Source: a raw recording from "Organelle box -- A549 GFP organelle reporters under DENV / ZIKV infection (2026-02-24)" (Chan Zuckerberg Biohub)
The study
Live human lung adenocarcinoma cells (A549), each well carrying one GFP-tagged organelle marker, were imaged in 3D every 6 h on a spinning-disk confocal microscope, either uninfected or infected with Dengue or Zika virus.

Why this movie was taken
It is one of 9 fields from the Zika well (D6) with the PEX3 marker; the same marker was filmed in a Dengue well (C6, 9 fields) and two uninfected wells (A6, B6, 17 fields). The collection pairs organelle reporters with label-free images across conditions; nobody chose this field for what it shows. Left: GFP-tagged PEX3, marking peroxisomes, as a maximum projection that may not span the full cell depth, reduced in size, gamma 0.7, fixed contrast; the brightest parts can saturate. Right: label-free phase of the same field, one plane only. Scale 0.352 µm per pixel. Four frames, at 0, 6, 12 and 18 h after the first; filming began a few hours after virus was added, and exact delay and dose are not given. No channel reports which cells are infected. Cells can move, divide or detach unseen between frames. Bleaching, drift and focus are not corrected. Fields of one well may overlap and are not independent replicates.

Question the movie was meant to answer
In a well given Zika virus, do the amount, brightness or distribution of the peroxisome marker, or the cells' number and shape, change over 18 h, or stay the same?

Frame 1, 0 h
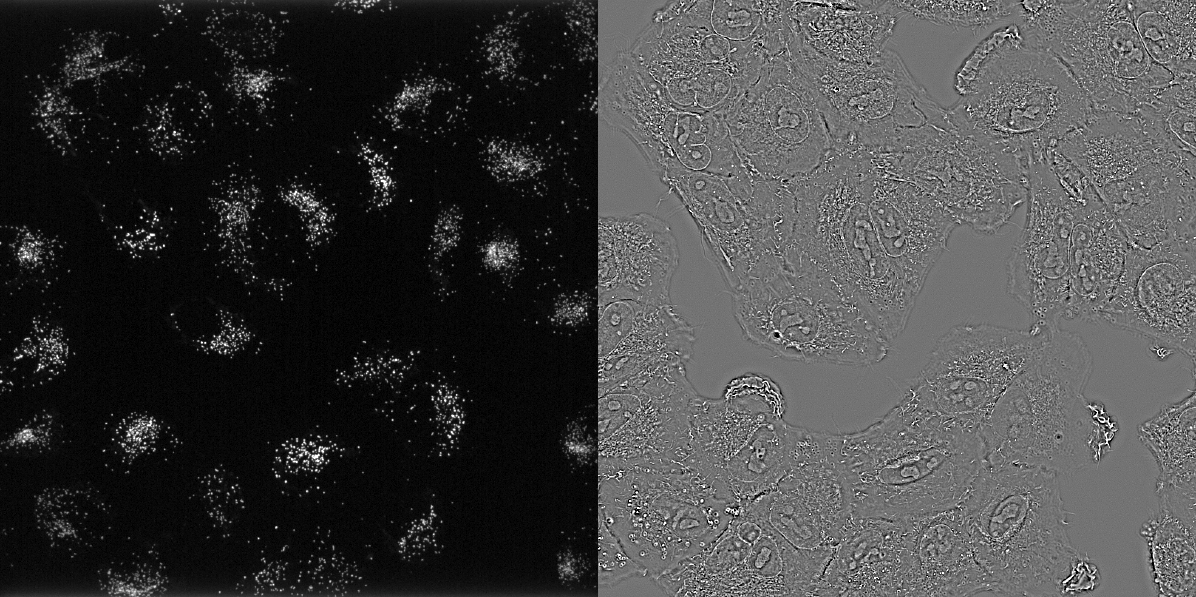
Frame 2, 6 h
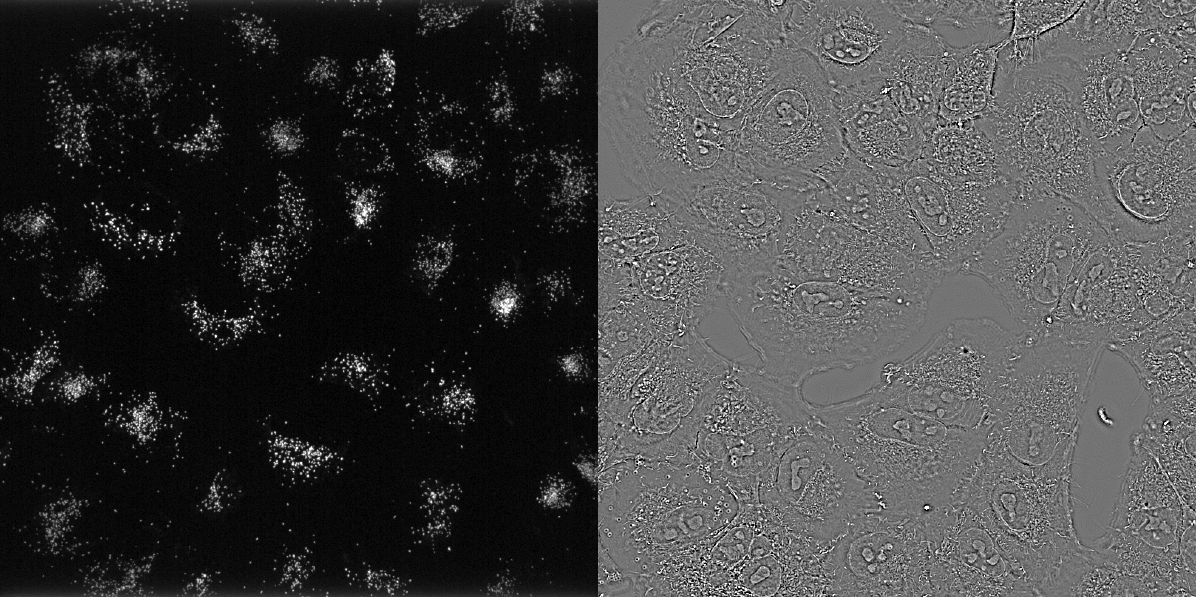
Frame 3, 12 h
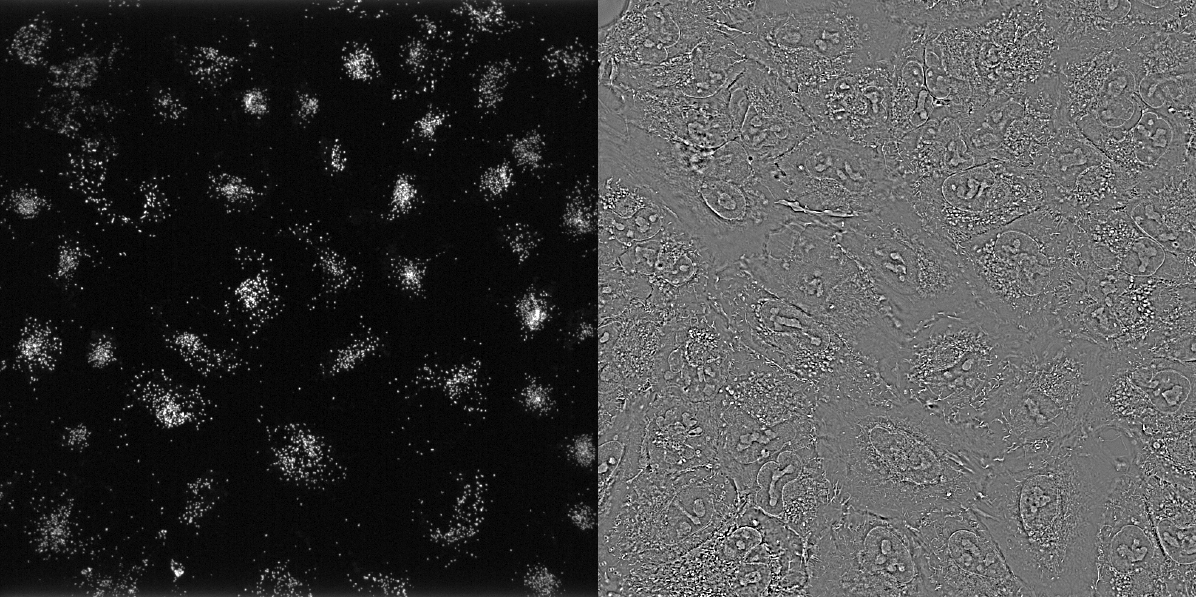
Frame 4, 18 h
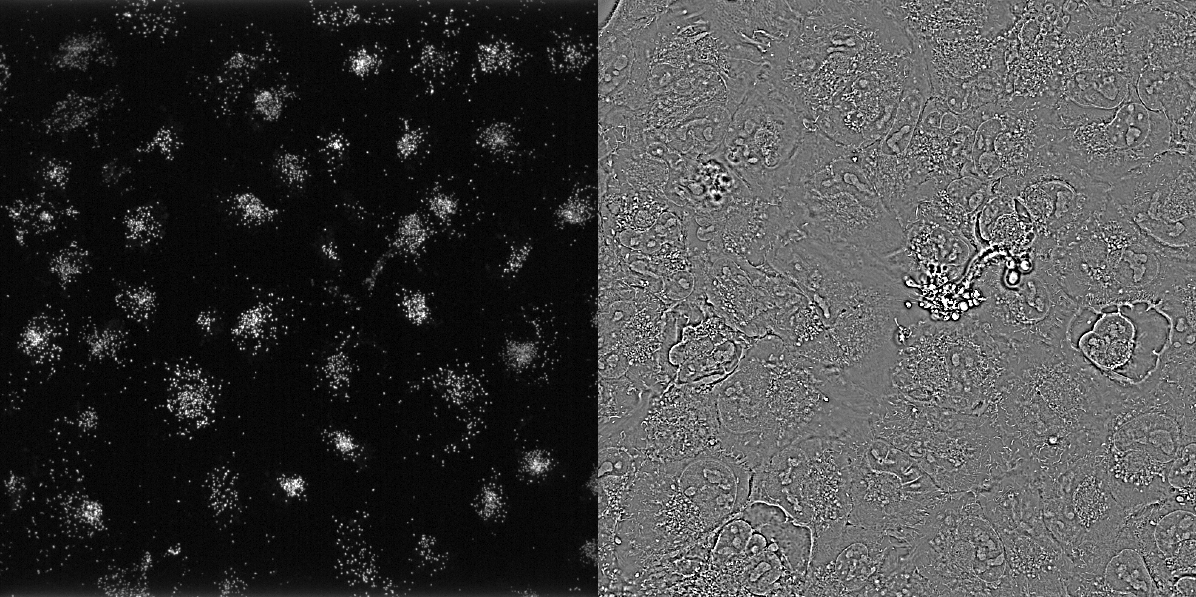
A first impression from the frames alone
Peroxisomes gather into small, round juxtanuclear clusters beyond what crowding gives in uninfected fields. The frames show open crescents and loose strips at 0 h giving way to compact round clusters by 12-18 h. Earlier measurements put the typical core at about 104 falling to 56 µm² and the axis ratio at 0.61 rising to 0.84. A second field of the same Zika well behaved alike, while three uninfected fields that crowded similarly ended near 90 µm² and 0.73, and one Dengue field near 83 µm² and 0.74. In other work Zika replication membranes gather at the microtubule-organising centre in infected A549 cells. Peroxisomes may be carried or trapped there, which would be relocation without loss and would come before the peroxisome depletion reported later. That link is inference, because infection is unmarked.

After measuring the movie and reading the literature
Peroxisome clusters slightly rounder in a Zika well
Eighteen hours into filming, 29 of 75 peroxisome clusters in two fields of one Zika-exposed well were small and round, against 19 of 110 in three similarly crowded uninfected fields, but whether infection, cell height or the well itself causes this modest difference is untested because no infected cells were marked.

The tests that would tie this to infection (an infection stain, a centrosome marker, 3D stacks, a transport block, a second Zika well) cannot be run here, and the one internal test went against the link. Within the Zika fields, 27 of 65 cells show a textured phase zone around the peroxisome cluster, yet these cells are no more compact than the others, and the others are still more compact than controls.

What is seen: in the main Zika field, loose peroxisome crescents become rounder, tighter clusters. Core axis ratio rises from 0.59 to 0.77 and the area holding half the light falls from 90 to 51 µm², most of the shrinkage by 6 h. At 18 h, 29 of 75 clusters in two Zika fields are compact and round, against 19 of 110 in three uninfected fields and 1 of 25 in one Dengue field. Clusters are as closely spaced in controls, and the difference survives adjustment for spacing and marker light.

The effect is modest. Core area separates 5 of 6 Zika-control field pairs, but half-light area 3 and roundness only 2. Zika field 2 overlaps control A6, roundness does not differ from the Dengue field, a second elongation measure is null, puncta neighbour counts are null, and the Zika fields began more spread than controls. All of it comes from two fields of one well.

Projection could contribute. The GFP panel is a maximum projection, phase is one plane, and image sharpness falls in the virus wells relative to controls by 18 h, so taller or differently focused cells are not excluded.

The phase channel gives a second difference: a finer centre with a coarse granular ring around the clusters, in 27 of 65 Zika and 9 of 99 control cells at 18 h, with no detectable difference at 0 h. It was scored by eye in 13 of 24 versus 0 of 24 crops, imperfectly blinded. It is not Zika-specific: the Dengue field has a low ratio from the start.

The best guess, at about 45%, is gathering at Zika's juxtanuclear replication compartment. The nearest paper opened, PMC13288479, shows such compartments at the microtubule-organising centre in about 80% of Zika-infected A549 cells by 24 h and, for West Nile virus, mitochondria condensing there; it never mentions peroxisomes. The Zika peroxisome paper reports depletion, not position; here puncta numbers rise. What is left as new is only peroxisome position, an expected extension of known organelle gathering and untested as to cause.

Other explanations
1. Confluence/packing, about 20% as main cause, likely a contributor. FOR: c50 in the A6 field falls 80→58 µm² as it closes, and the main field is confluent earliest. AGAINST: controls are spaced as tightly at 18 h with fewer compact clusters; the adjusted effect persists. Time since confluence was not matched.
2. Well difference unrelated to infection, about 20%. FOR: one Zika well; fields differed at 0 h; Zika cells without the phase zone are also compact. AGAINST: the 0 h difference runs the other way and the phase ratio was equal to controls at 0 h.
3. Projection, cell height or focus, about 15%. FOR: only a maximum projection that may miss depth and one phase plane are available; sharpness falls in the Zika and Dengue wells relative to controls by 18 h; taller cells would look tighter from above. AGAINST: blur alone enlarges clusters rather than shrinking them. Needs stacks.
4. Dying or vacuolated cells. Present at 18 h in the Zika fields, but most marked compact clusters lie in flat intact cells (by eye). Unlikely.
5. Saturation or bleaching: no matching change. Unlikely.

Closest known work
NEAREST: PMC13288479 (opened, passages): WNV and Zika in A549; replication vesicles, ER and ubiquitinated proteins gather at the MTOC in a vimentin cage by 24-30 h; for WNV, mitochondria condense onto them. Same: cell line, virus, timing, one-sided juxtanuclear shape measured as circularity. Differs: searching it for peroxisom/PEX3/PMP70 gave no match. Left as new: only the position of peroxisomes, if it proves infection-linked.
PMC8699624 (opened, passages): toroidal Zika viroplasm round the centrosome with Golgi; no peroxisome passage returned.
PMC13517270 (opened, passages): NS3 alone builds a similar compartment recruiting ER and Golgi; no peroxisome passage returned.
PMC10754076 (opened, passages): ER concentrated in 50-300 µm² perinuclear compartments, independent of microtubules and actin.
PMC6678468 (opened, results read): Zika lowers peroxisome number 60-70% by 48 h in fetal astrocytes; number, not position.
PMC8874546 (opened, passages): Zika capsid lowers peroxisome abundance in A549.
PMC10916854 (not opened, abstract): dynein-tethered peroxisomes as an engineered transport readout; no virus.

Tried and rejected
- Puncta pair correlation and neighbour counts: no separation between conditions.
- Whole-territory axis ratio: no significant difference at 18 h.
- Cell-by-cell link between phase zone and compactness: none.
- GFP radial profile: no ring or hollow core of peroxisomes in any condition.
- Phase zone as a Zika-specific marker: rejected; the Dengue field is low from 0 h and differs from all three controls at 18 h (p=0.009-0.041), without rounder clusters.
- My first statement that sharpness does not track the effect was wrong: it is lower in virus wells at 18 h.
- Crop scoring is supporting only.

